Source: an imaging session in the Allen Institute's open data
# A mouse that sprints while it drinks, and the interneurons that do not follow

Running is one of the surest ways to excite the inhibitory neurons of mouse visual cortex. This mouse had a habit that puts the rule to a test. Mice in her task typically stop running to lick. She did brake for the first lick, but once water arrived she drove the wheel forward while she drank. She did so after 141 of her 153 rewards, reaching a median peak of 21 cm/s. At other times she ran at much the same speed with no water involved.

Her interneurons treated the two movements as different events. An ordinary run recruited more than four in five of them. The drinking sprint left their average activity unchanged. The split was sharpest in a band of superficial cells that become active in the gaps between images. Ordinary running drove these cells hard, but after water they sank even while the wheel was turning.

## The circuit and the experiment

Inhibitory neurons in the upper layers of primary visual cortex fall into a few families. Parvalbumin cells inhibit the bodies of excitatory neurons, and somatostatin cells inhibit their dendrites. VIP cells, named for a peptide they contain, mainly inhibit somatostatin cells and are inhibited by them in return. Layer 1 holds further types that spread slow inhibition. Locomotion raises activity in the first three families during visual stimulation (Pakan et al., 2016, eLife). Part of this drive is thought to come from axons that release acetylcholine, which signal whether a mouse is moving more than how fast (Yogesh and Keller, 2024, eLife).

Here the calcium indicator jGCaMP8s was targeted to all inhibitory types in a six-month-old female. A two-photon microscope followed 806 cell bodies for an hour, at eight depths from 37 to 334 µm, in a column 400 µm wide. The recording does not reveal which family a cell belongs to, so every family name attached to these cells below is a guess. Activity is given in points. One point is a 1% change from baseline fluorescence, written % ΔF/F in the figures.

The mouse was in a training stage of a change-detection task. One of eight natural images flashed for a quarter of a second, followed by half a second of grey, over and over. The image changed only once she had held off licking for three seconds or more, and licking at the change earned water. After five free rewards, she caught 148 of 183 changes (81%), with a median delay of 0.34 s. She was also impatient. She began a bout of licking about every 4.5 s, and licked at 23% of the repeated images that followed a pause in her licking.

## 1. The same speed has two different effects

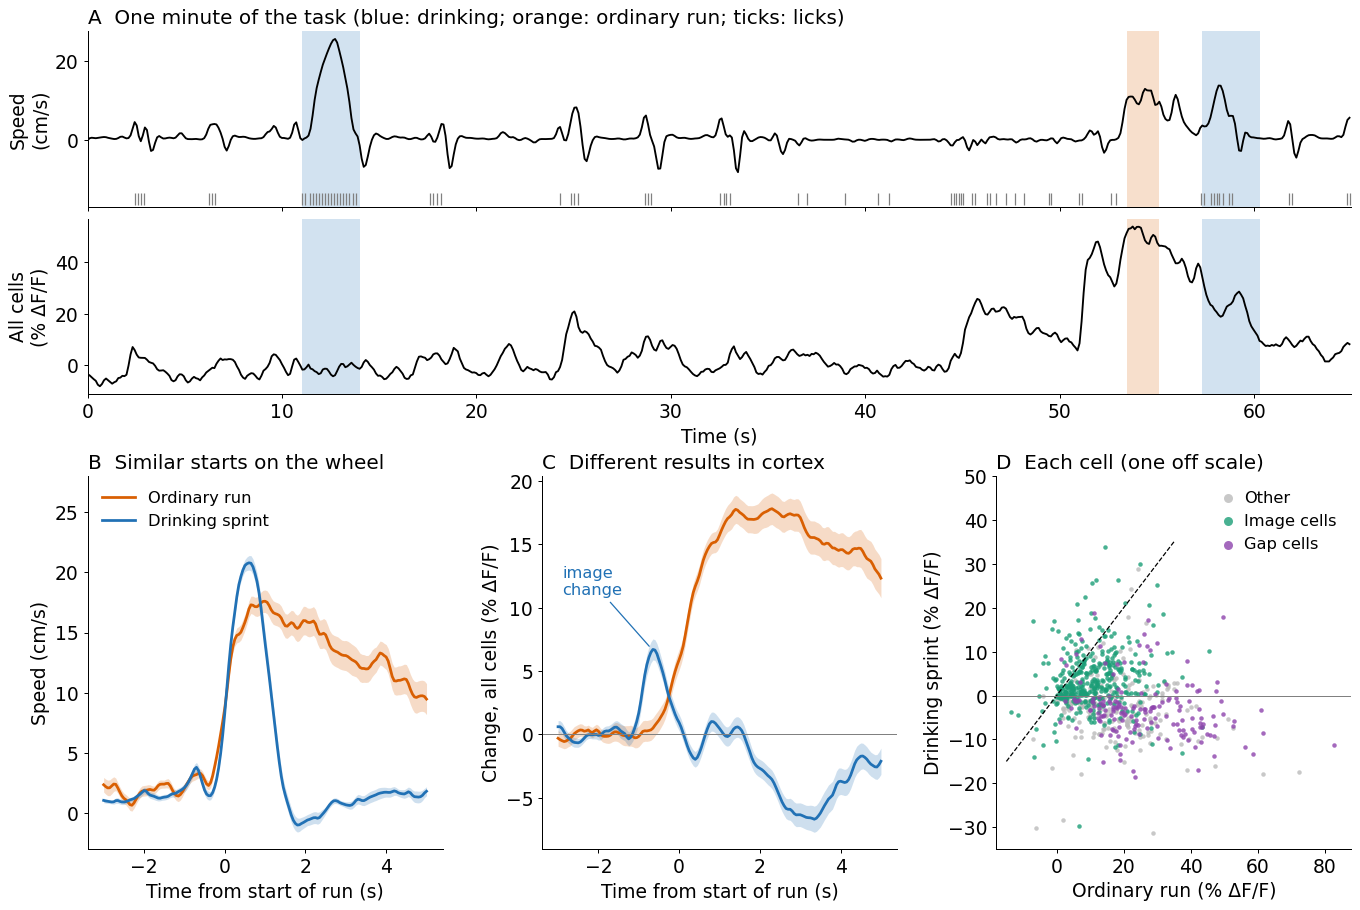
From a near standstill, 63 ordinary runs and 75 drinking sprints began in much the same way, averaging 15 and 16 cm/s over their first 1.2 s. About a second into an ordinary run, the average interneuron had gained 15.9 ± 0.9 points (mean and standard error). At the same moment in a sprint it had gained 0.3 ± 0.7.

Ordinary runs reliably raised 672 cells and lowered 4. Sprints raised 173 and lowered another 173, so the flat average hides real responses. Cells below 200 µm tended to rise a little, and cells nearer the surface tended to fall. Each pattern repeated well from trial to trial, yet the two had little in common. If anything, the cells most excited by ordinary runs fell during sprints (rank correlation −0.2).

Sprints lasted only about a second, but their brevity does not explain the difference. The 28 shortest ordinary runs, typically 1.4 s long, still gave the full 16 points. The contrast held in both halves of the hour, and it did not depend on removing the glow of the surrounding tissue.

Every sprint came with a new image, licking and water, so three explanations remain open. The "running signal" could be an arousal signal that accompanies ordinary runs but not sprints. Outside drinking, though, it was closely tied to movement. The early rise in the example minute above was unusual, and in a still mouse the population reached its typical running level less than 1% of the time. Alternatively, a true locomotor drive could be cancelled by a suppression that comes with drinking. The sprint could also be a different movement, a paddling at the spout that the wheel cannot tell from a gait. In each case, wheel speed alone misdescribes what these cells receive.

## 2. Deeper cells answer the image, and a superficial band fills the gaps

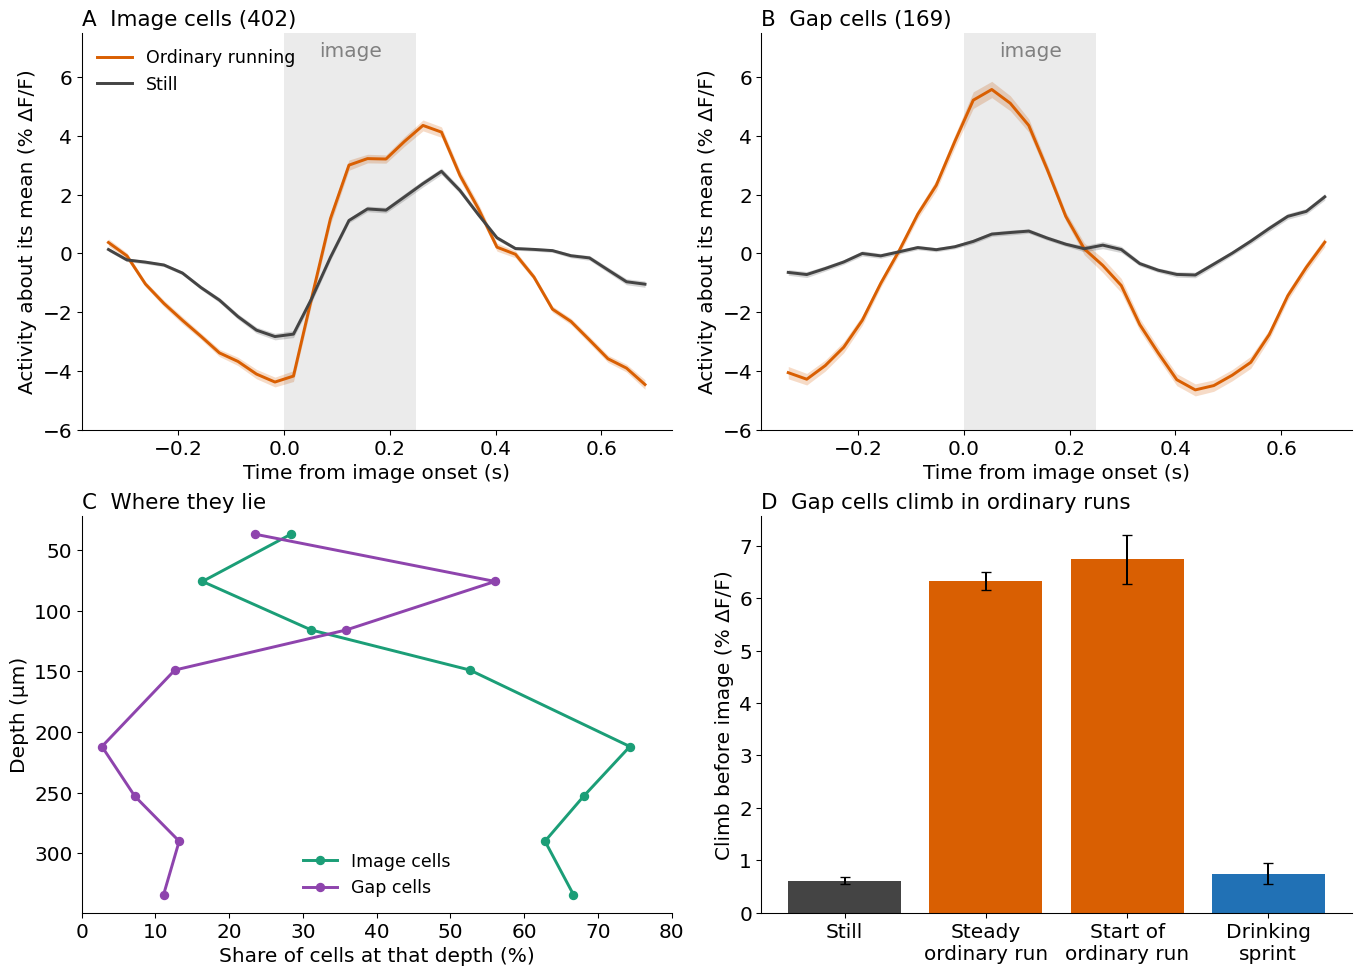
Half of the interneurons, 402 cells, behaved like conventional visual neurons. These "image cells" began to rise about 50 ms after an image appeared and faded during the grey. Another 169 cells (21%) did roughly the reverse. These "gap cells" began to climb about 0.2 s after an image vanished, peaked just after the next one arrived, and then fell. The remaining 235 fitted neither description. The two groups are the ends of a continuum, but a cell's place on it was stable. Of 154 cells that climbed in one half of the trials, 153 also climbed in the other half.

The groups lay at different depths. Gap cells made up 56% of the interneurons at 76 µm and 36% at 116 µm, roughly where layer 1 meets layer 2. Below 200 µm they made up only 9%, while image cells made up 68%. The shallowest plane held about a quarter of each. The climb belonged to the cell bodies and was nearly absent from the tissue around them.

Both groups carried information about the picture. On a single repeated flash, 100 image cells identified which of the eight images was showing 53% of the time, and 100 gap cells did so 38% of the time. Chance is about 13%. All 806 cells together reached 82%.

Gap cells resemble the VIP cells described in this task, which ramp up between familiar images and are suppressed when an image appears (Garrett et al., 2020, eLife). The shallowest may include layer 1 types. Image cells are probably parvalbumin and somatostatin cells driven by nearby excitatory neurons. The climb need not be a prediction of the next image. A cell that receives steady excitation, and is inhibited by each flash, would recover during every gap in just this way.

## 3. Ordinary running switches on the climb, and the sprint does not

During sustained ordinary running, 734 cells (91%) were more active than at rest. Image cells rose from an average of 6 points to 23, and gap cells rose from 9 to 57.

Running also changed how each group followed the flashes. The response of image cells grew 1.6-fold, from 4.1 to 6.5 points. It grew reliably in 210 of them and shrank in 17. The whole population identified the image on 91% of flashes during running and 77% at rest.

For gap cells the change was far larger. Their climb over the last part of the grey measured 0.6 points at rest and 6.3 during running. It was steady through the hour, and nearly as large when the mouse was slowing down as when she was speeding up. A high overall level was not enough to produce it. With gap cells equally bright, the climb was about four times larger if she was running. Garrett and colleagues found clear ramps in VIP cells of stationary mice, so the weakness at rest is notable. It may reflect this animal, this stage of training, a stricter meaning of "still", or a different mix of cell types.

The sprint pulled the two effects of running apart. Less than a second into an ordinary run, the climb was already 6.7 points. In a sprint it was 0.7, as though the mouse were standing still. Yet image cells kept their enlarged response. They answered the third showing of a new image with 8.0 points during a sprint. After missed changes, when no water came, the same showing drew 8.3 points if the mouse was running and 5.3 if she was still.

Those last two values rest on only 14 and 15 trials, but the rewarded trials agree. The response was about 5 points on the eight occasions when she drank with the wheel barely moving, and 9 in fast sprints. Repeats shown while she licked without running also drew only 5. Image cells can therefore apparently be amplified without help from gap cells. One input, tied to movement, may enlarge visual responses. A second, present in ordinary runs but absent or blocked during drinking, may supply the excitation that gap cells need before each flash can carve a rhythm into their activity.

## 4. Water turns the population down

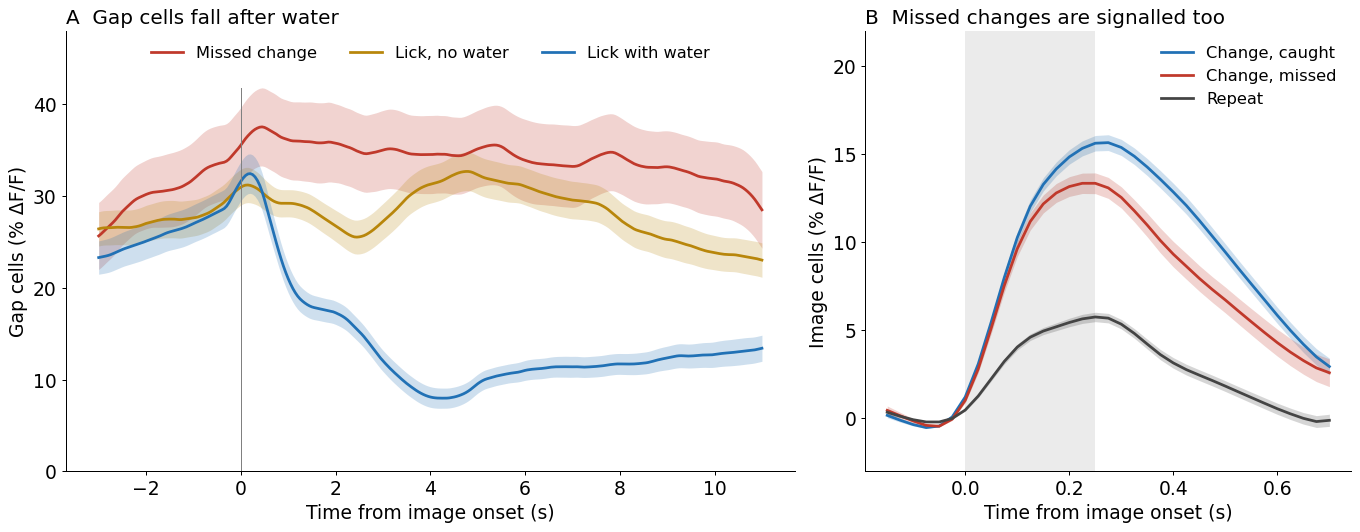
Gap cells stood at 28 points just before a change that the mouse caught. About four seconds later they had fallen to 9, and after ten seconds they had recovered only to 13. Unrewarded licks made from the same starting level left them at 30 points after four seconds. Missed changes left them high as well. Neither a brief lick nor a new image was therefore enough to cause the fall.

The decline reached 684 of the 806 cells, and only two rose. It looked like running in reverse, partly because water often ended a run. The cells most excited by running in the first half-hour were those most lowered by water in the second (correlation −0.76).

Much of the long tail reflects what the mouse did next. She was running during only 2% of the flashes a few seconds after a reward, compared with 32% once she had gone 20 s without one. But stopping cannot explain everything. When she was still both before and after drinking, the average cell fell from 9.7 to 3.5 points. Around unrewarded licks with the same stillness and a similar starting level, it held steady at about 9.

This is unexpected if gap cells are VIP cells. In mice first learning an auditory task, reward excited most VIP cells across the cortex, including visual cortex (Szadai et al., 2022, eLife). Here most gap cells were less active during drinking than after an unrewarded lick, and almost none was more active. A minority were higher for the first 0.3 s, when the new image could equally have been the cause. A plausible guess is that water has stopped being surprising to a mouse that earns it on four changes in five. Drinking would then mainly end a bout of seeking, and withdraw the arousal that went with it. The session cannot separate the value of the water from the act of consuming it.

## 5. Missed changes still reach the interneurons

A new image drove image cells 2.7 times as strongly as the repeat before it, 13.3 points against 5.0. Across the population, 466 cells preferred the change and 7 preferred the repeat. When the mouse ignored a change, the extra response was gone by the very next flash. This is what one would expect if image-specific excitatory inputs adapt after a single showing, and a new image recruits fresh ones.

The 35 missed changes drew 11.9 points, only modestly less than the 13.6 drawn by caught ones. Running, which enlarges responses, hid part of the difference, and the nine misses made while she was still drew about 30% less than comparable catches. Even so, the average response of image cells distinguished a change from a repeat in 90 to 95% of pairings, whether or not the mouse licked. The population identified the new image correctly on all 35 misses. Repeats that provoked a mistaken lick looked much more like other repeats than like changes.

Most of her errors therefore probably arose after this stage of vision. The highly active running state did not make her a more eager responder either. She caught 76% of changes while running and 86% while still, and her mistaken licks fell from 27% to 11% of repeats when she ran.

## 6. When the images stop, gap cells surge

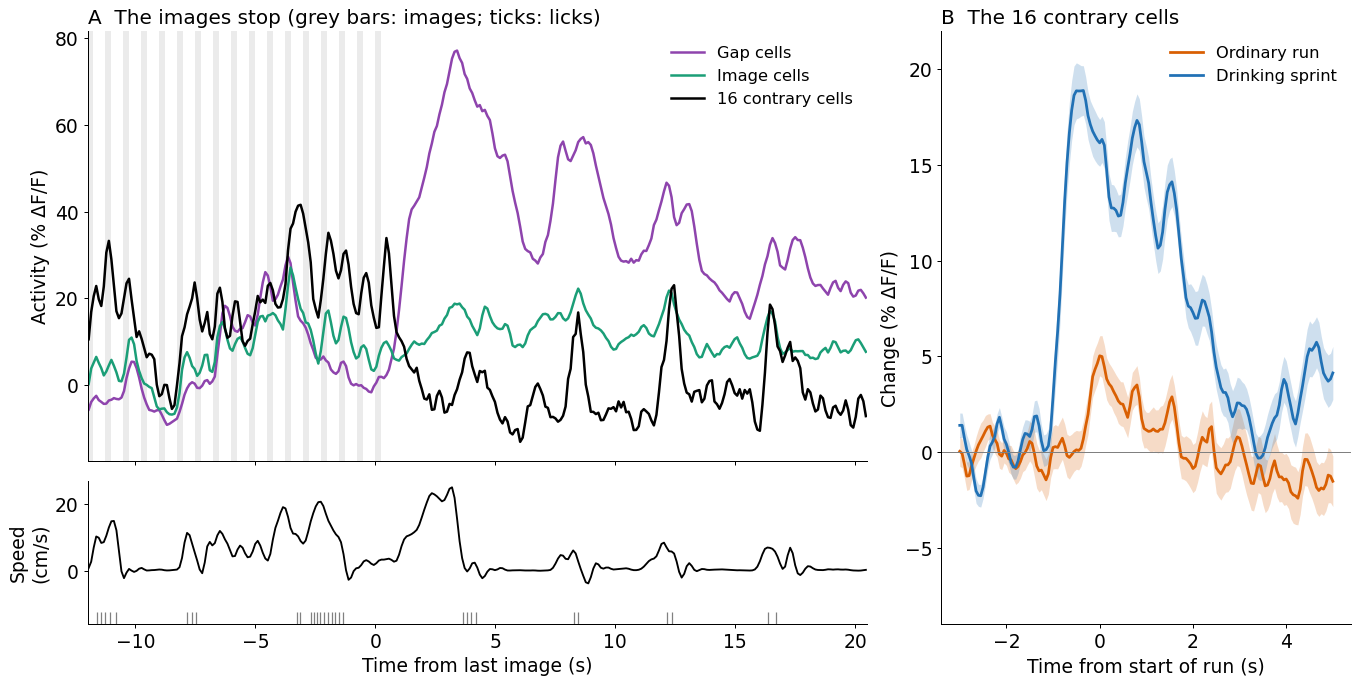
The recording continued for 20 s after the last image. Gap cells were low at that moment, just after a reward. When the next flash failed to arrive they rose steeply, reaching about 75 points at 3.4 s as the mouse ran at up to 25 cm/s. The run accounts for much of that peak, but the rise outstripped and outlasted her movement. Over ten seconds gap cells averaged 48 points, where her running and recent rewards predicted about 20. So large an excess occurred in about 2% of ten-second stretches during the task. Image cells stayed near their predicted level.

The mouse kept licking at the blank screen, in bouts about four seconds apart, and gap cells swelled and subsided in shrinking waves at the same pace. Her licking rhythm evidently did not need the flashes. Cells that fluctuated together during the task also tended to do so on the 36 s of grey before and after it. The two patterns of pairing correlated at 0.55, compared with about 0.7 for equally short pieces of the task itself. Much of the coordination among these cells thus persists without images, in part because they rise and fall with the same state.

The surge fits the idea that each flash holds gap cells down. VIP cells are known to be suppressed by high-contrast stimuli (Millman et al., 2020, eLife). On grey before the task began, gap cells averaged only 15 points, but the mouse was then almost still. Removing the images may simply unmask the drive that comes with activity, or the failure of an expected image may add to it. The surge happened once, so it is an observation awaiting repetition.

## 7. Sixteen cells go the other way

Sixteen "contrary" cells, scattered from 116 to 334 µm, gained 14 points during sprints and 2 during ordinary runs. They were picked for this contrast, which inflates it. The sprint itself did not seem to drive them. Their rise began with the image change and first lick, about a second earlier, and was complete before the sprint started. From rest, it was as large after weak sprints as after vigorous ones. It lasted through drinking, and did not persist after missed changes.

These cells responded strongly to both images and licking, as their selection would favour. Fourteen ranked among the 60 most reliably image-driven cells in the column. All sixteen responded to unrewarded licks, by 9 points on average, although weaker lick responses were common and about two-thirds of all cells had one. When the images ended, the sixteen dropped from their task average of 10 points to −3, and then burst as a group at each of the four bouts of licking. They were also low on grey before the task, so the loss of visual drive is enough to explain the drop.

Two of them, at 116 and 212 µm, were the clearest cases of suppression by running. They dimmed by up to 5% during ordinary running while the tissue around them brightened. Their slow fluctuations opposed those of the gap cells (correlations −0.44 and −0.51). The dimming built up over about two seconds, which is slow for a jolt of the brain, though such movement was not measured. Ten other cells seemed suppressed by running, but only relative to their brightening surroundings, so they are doubtful.

The two suppressed cells could be targets of the gap cells, released whenever that inhibition lifts. They could instead be inhibited directly by arousal. Some parvalbumin cells are suppressed during running, and interneuron types differ in whether their acetylcholine receptors excite or inhibit them (Bugeon et al., 2022, Nature). The group's response to licking might be a motor signal, or a visual consequence of moving the face or eyes.

## What this adds up to

In this one mouse, inhibitory activity in the upper visual cortex varied on two time scales. Within each flash cycle, it alternated between deeper image cells and superficial gap cells. Over seconds, nearly the whole population rose with ordinary running and sank after water. The superficial half of the alternation was strong during ordinary running, and faint both at rest and in the drinking sprint.

Whether the slow state is arousal remains a guess. Neither the pupil nor any neuromodulator was measured here, and no excitatory cells were recorded. The guess does make a prediction. In a mouse with this habit, the pupil and the acetylcholine-releasing axons should respond to ordinary runs and largely ignore the drinking sprint. If they respond to both, then something that comes with drinking is probably holding the gap cells down.

